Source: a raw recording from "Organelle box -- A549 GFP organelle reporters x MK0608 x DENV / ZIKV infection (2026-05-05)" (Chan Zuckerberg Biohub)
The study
Live human lung adenocarcinoma A549 cells carry one GFP organelle marker and one mCherry virus reporter. Wells combine dengue virus, Zika virus or no infection with MK-0608, which blocks viral genome replication, or its solvent DMSO. With this marker, the conditions are uninfected with DMSO, uninfected with 30 uM MK-0608, and Zika with DMSO.

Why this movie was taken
It is one of 16 fields of well G2, the uninfected, DMSO vehicle control; fields may overlap and are not independent replicates. Top left: GFP-G3BP1, a stress granule marker. Top right: label-free phase, one plane. Bottom left: mCherry pAL17, a Zika translocation sensor; from general knowledge, not the record, such sensors are anchored in the endoplasmic reticulum and enter the nucleus once cut by the viral protease. Bottom right: merge, GFP green, mCherry magenta. Spinning-disk confocal, 0.353 µm per pixel; four frames at 0, 6, 12 and 18 h after the first, so cells can move, divide or detach unseen. GFP is a maximum projection that may not span the cells' depth. Fluorescence is reduced in size, gamma 0.7, and bright parts can saturate; bleaching, drift and focus are uncorrected.

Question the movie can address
Without virus or drug, how are G3BP1 and the sensor distributed, and do they or the cells change over 18 h?

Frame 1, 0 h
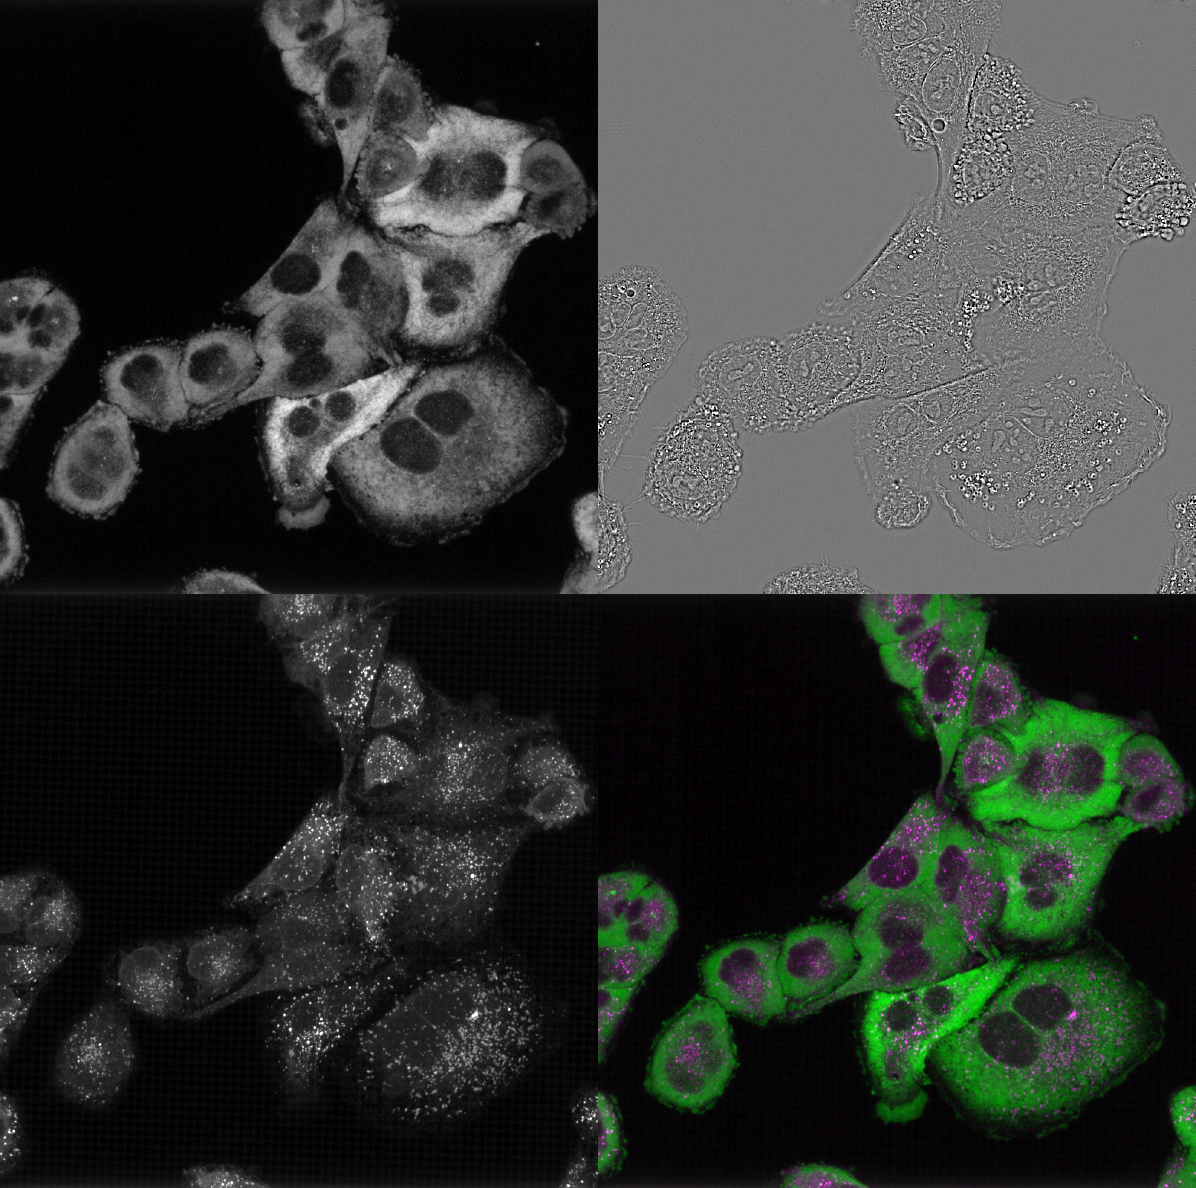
These A549 cells, a lung adenocarcinoma line, are in a resting, unstressed state as far as G3BP1 can report. G3BP1 is an RNA-binding protein that normally stays dispersed in the cytoplasm. From other work, when stress stalls translation and releases mRNA from ribosomes, G3BP1 and that RNA condense into stress granules within minutes to an hour. Here GFP-G3BP1 fills the cytoplasm and is low in the nuclei, with only a few faint specks in some cells and no field of bright granules. Its level differs strongly between neighbours, probably reflecting uneven expression and cell thickness.

The Zika sensor should stay tethered to ER membrane unless the viral protease cuts it, and no virus is present. Accordingly, most nuclei lack strong mCherry, but the sensor is not a smooth ER network: bright cytoplasmic puncta stand over a dim haze, often clustered beside nuclei. These may be lysosomes holding acid-resistant mCherry, or sensor aggregates; no marker here decides.

The cells form a loosely joined island with open substrate around it. A very large, spread cell holds two nuclei, suggesting failed cytokinesis or fusion, while rounder, granular cells sit at the edges. The next 18 h test whether this baseline holds without infection or drug.

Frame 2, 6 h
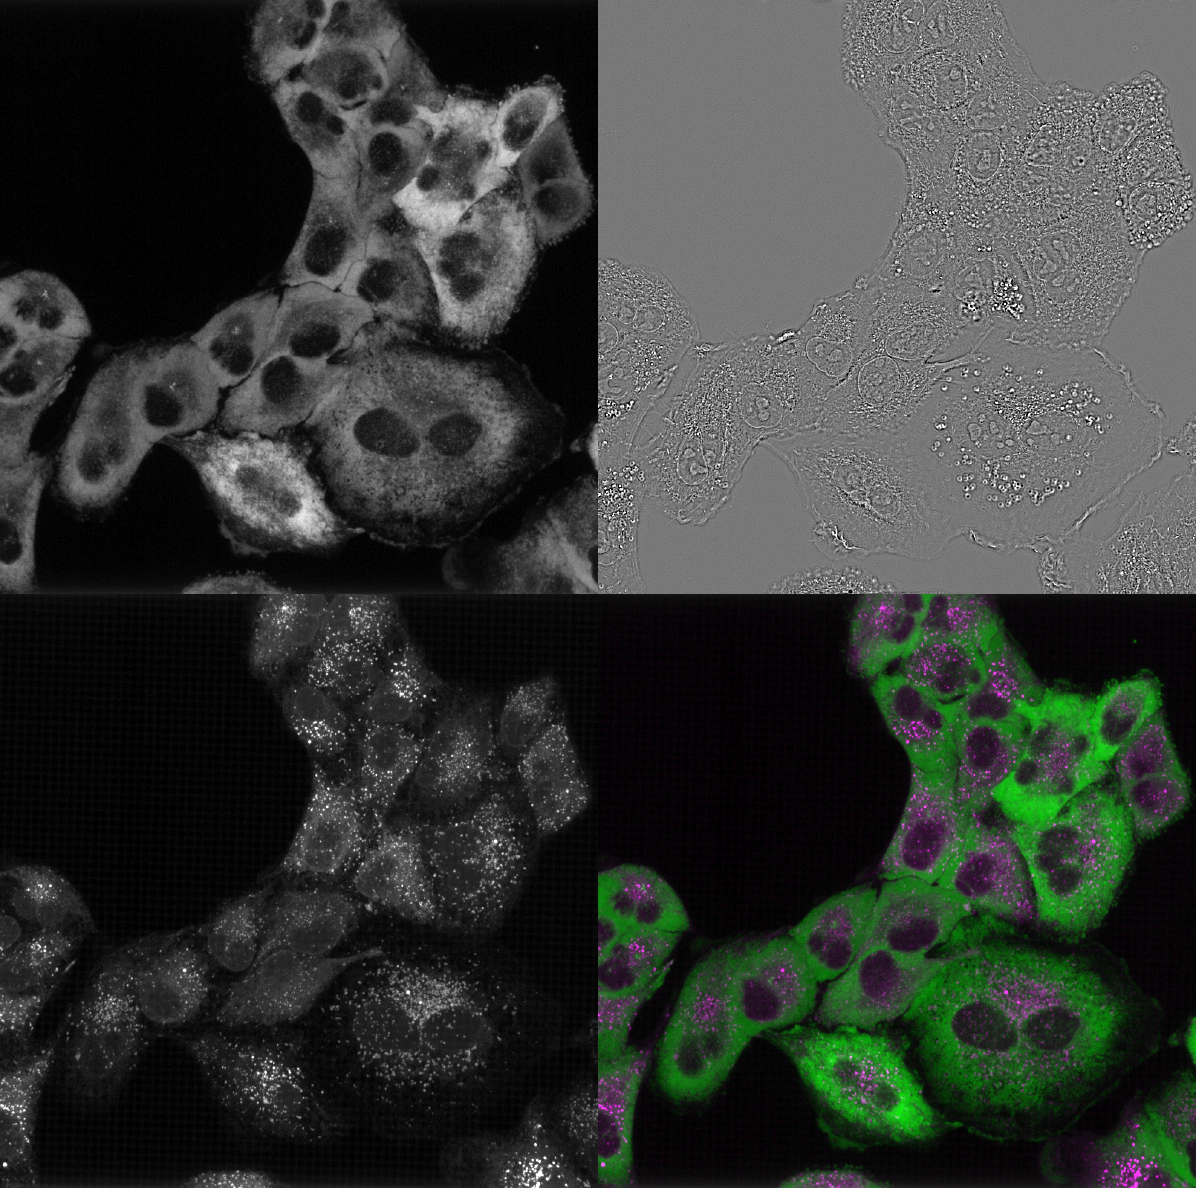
Many cells are spreading and tightening their contacts, while G3BP1 stays dispersed. The rounded, granular cells in the chain near the island's free end have flattened and joined their neighbours, and the island is more continuous, probably through actin-driven spreading, migration and cadherin adhesion. Spreading is uneven: compact, granular cells still bulge at the island's opposite flank. More cells occupy the field, but six-hour gaps cannot separate division from arrival.

The giant cell's two nuclei, pressed together at 0 h, now sit slightly apart. Its sensor puncta and phase granules have drawn in, their median distance from the nuclear pair falling from about 24-25 to 19 µm, and a thin, GFP-poor margin surrounds them. The puncta, earlier concentrated on the side facing open substrate, now surround the nuclei and crowd the cleft between them. Dynein-driven transport of lysosomes or other vesicles toward the microtubule-organizing centre could do this, as could thinning of the edge or nuclear movement.

No cell has built a field of stress granules. The brightest cell, beside the giant cell, holds two nuclei as it did at 0 h; its mottled GFP probably reflects organelles excluding cytosol. Sensor puncta persist. Some nuclei carry mCherry haze close to cytoplasmic levels, as at 0 h, so weak nuclear signal here is not evidence of viral cleavage.

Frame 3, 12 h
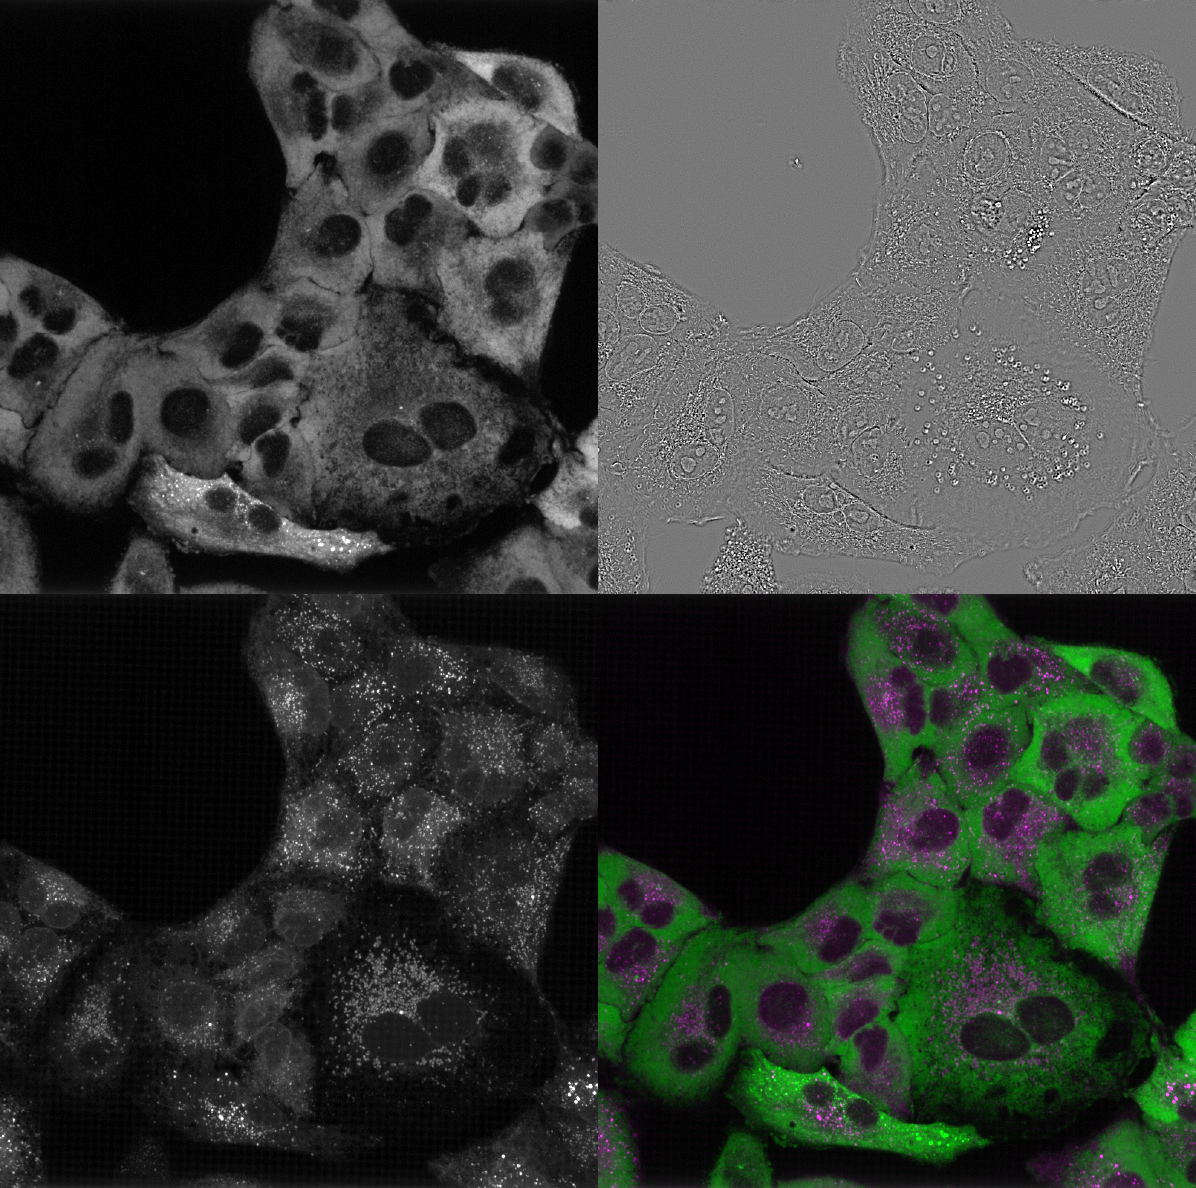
One cell has now condensed G3BP1 into granules, while its neighbours keep it dispersed. The strongly expressing cell below the giant cell, mottled at 6 h, is apparently the same one stretched out, still with two nuclei. It carries about 25-40 bright foci, the largest nearly 3 µm across and lying in its tapered end. Stress granules are the likely reading. High G3BP1 can drive assembly, and overexpression alone is sufficient in other work [PMC13036192]. Yet this cell was at least as bright at 0 and 6 h without such foci, so abundance may have primed it while a private stress stalled its translation. Aggregated GFP-G3BP1 could look alike. The tapered-end foci lack matching sensor puncta, arguing against mCherry bleed-through. Quiet neighbours make a shared stress from medium or DMSO less likely.

The sensor is becoming less punctate: bright puncta per cell area have fallen by about half since 6 h, while the diffuse haze barely dims. Turnover of stored mCherry or preferential bleaching could explain this. In the giant cell the puncta now lie mostly on the island-facing side of the nuclei, opposite their 0 h position. No nucleus has gained strong mCherry.

The island keeps closing: the separate group at its side has joined it, and smaller cells now crowd between the chain and the giant cell, by division or migration.

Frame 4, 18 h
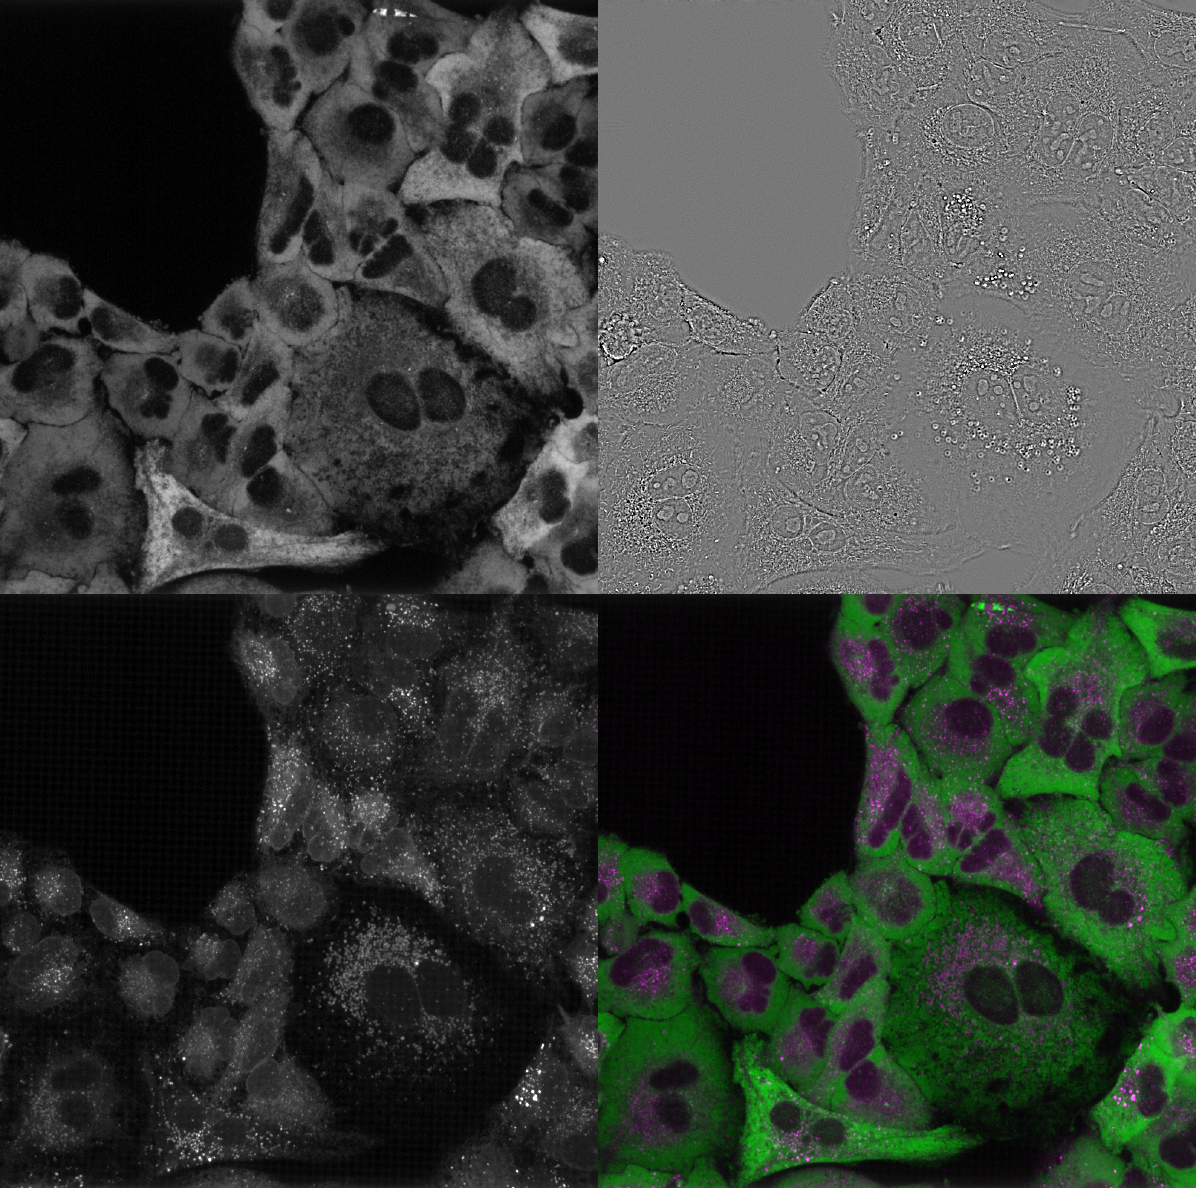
The cell that had condensed G3BP1 has dispersed it again. Still strongly expressing and with two nuclei, it has spread into a broad body with a long tail, and its cytoplasm is finely mottled without the bright foci. Mottling and sensor puncta remain sharp there, so focus loss is an unlikely explanation. This reversal favours stress granules over stable GFP aggregates: in other work, granules disassemble as translation resumes, with autophagy clearing more persistent ones [PMC8586141]. The cell remains much brighter than its neighbours, so high expression alone does not sustain the foci; a passing stress probably contributed.

Bright sensor puncta have thinned further, to about a quarter of their 0 h density, though the diffuse haze has dropped only by about a sixth. The giant cell keeps both nuclei and its one-sided cluster of fainter puncta. Turnover of stored mCherry, or bleaching of a slowly renewed pool, could cause this; movement into nuclei did not, because nuclear haze stays near the surrounding cytoplasmic level.

Small cells now pack the island's concave edge and the space beside the giant cell, and its larger neighbour has spread into open substrate, consistent with continued growth and migration. Several of the packed cells have deeply lobed nuclei.

No nucleus shows strong sensor accumulation. Over 18 h this uninfected field therefore shows mostly diffuse G3BP1, a fading punctate sensor and one transient episode of foci, a background to subtract before crediting virus.

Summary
G3BP1 is an RNA-binding protein that stays dispersed while translation runs and, from other work, condenses with released mRNA when translation stalls. The Zika sensor should stay on ER membrane until the viral protease cuts it. At 0 h these uninfected A549 cells held GFP-G3BP1 mostly diffuse in the cytoplasm and low in nuclei, with only faint specks in some cells, while the sensor formed cytoplasmic puncta. By 6 h, rounded cells at the island's free end had flattened and joined it, and the binucleate giant cell's puncta and phase granules had drawn in around its nuclei. At 12 h one strongly expressing binucleate cell carried about 25-40 bright G3BP1 foci, probably stress granules; by 18 h what appears to be the same cell had lost them and spread. Across the field, bright sensor puncta thinned to about a quarter of their 0 h density while the diffuse haze fell only by about a sixth. Meanwhile the island became continuous and more crowded, through division, migration or both. No nucleus gained strong sensor signal, as expected without viral protease.

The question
Partly answered. All four frames show mostly diffuse cytoplasmic G3BP1, and nuclear sensor haze stays near the surrounding cytoplasmic level throughout. The clearest G3BP1 change is the field of foci in one cell, absent at 6 h, present at 12 h and gone at 18 h. The clearest sensor change is the loss of bright puncta, which also occurs in other uninfected fields with and without MK-0608, so it is not special to this field. In a Zika-infected field viewed for comparison, many nuclei fill with sensor and many cells carry G3BP1 foci by 12 to 18 h, so both readouts can respond. Bright, broken GFP streaks at the field's edge at 18 h are unidentified, perhaps an object moving during the focal stack. Cells clearly spread and crowd. Six-hour gaps could hide other granules, which can form and dissolve within an hour, and leave divisions unseen. One field gives no frequency, and without a DMSO-free control it cannot isolate the solvent's effect. Bleaching is uncorrected, so the cause of puncta fading is open.

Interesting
First, one cell's G3BP1 foci were reversible, although it was at least as bright at 0 and 6 h without them. This could mean a private stress in a cell primed by high G3BP1. I am fairly confident of the change, less of its identity. Imaging every few minutes, with poly(A) RNA and eIF3 staining and cycloheximide, would test it; scoring foci against expression would test priming.

Second, the giant cell and the foci-bearing cell keep two nuclei for 18 h. The bright cell in the upper island has two nuclei at 0 h and, apparently the same cell, four G3BP1-poor lobes at 18 h, which phase outlines suggest are two bilobed nuclei. Failed cytokinesis, fusion or faulty chromosome segregation could explain multiple nuclei, and nuclear deformation the lobes. Causes are unknown. A DNA and membrane label with frequent imaging, plus chromosome counts, would separate them.

Third, sensor puncta fade faster than the haze, and in the giant cell they shift from the open-substrate side of the nuclei to the island-facing side while phase granules keep a more even ring. The puncta may be lysosomes, since mCherry resists acid quenching [PMC3931630], and the granules lipid droplets. I am confident of the fading, not of the identities. LysoTracker and a neutral-lipid dye would identify them, an unilluminated control would test bleaching, and dynein inhibition would test transport.

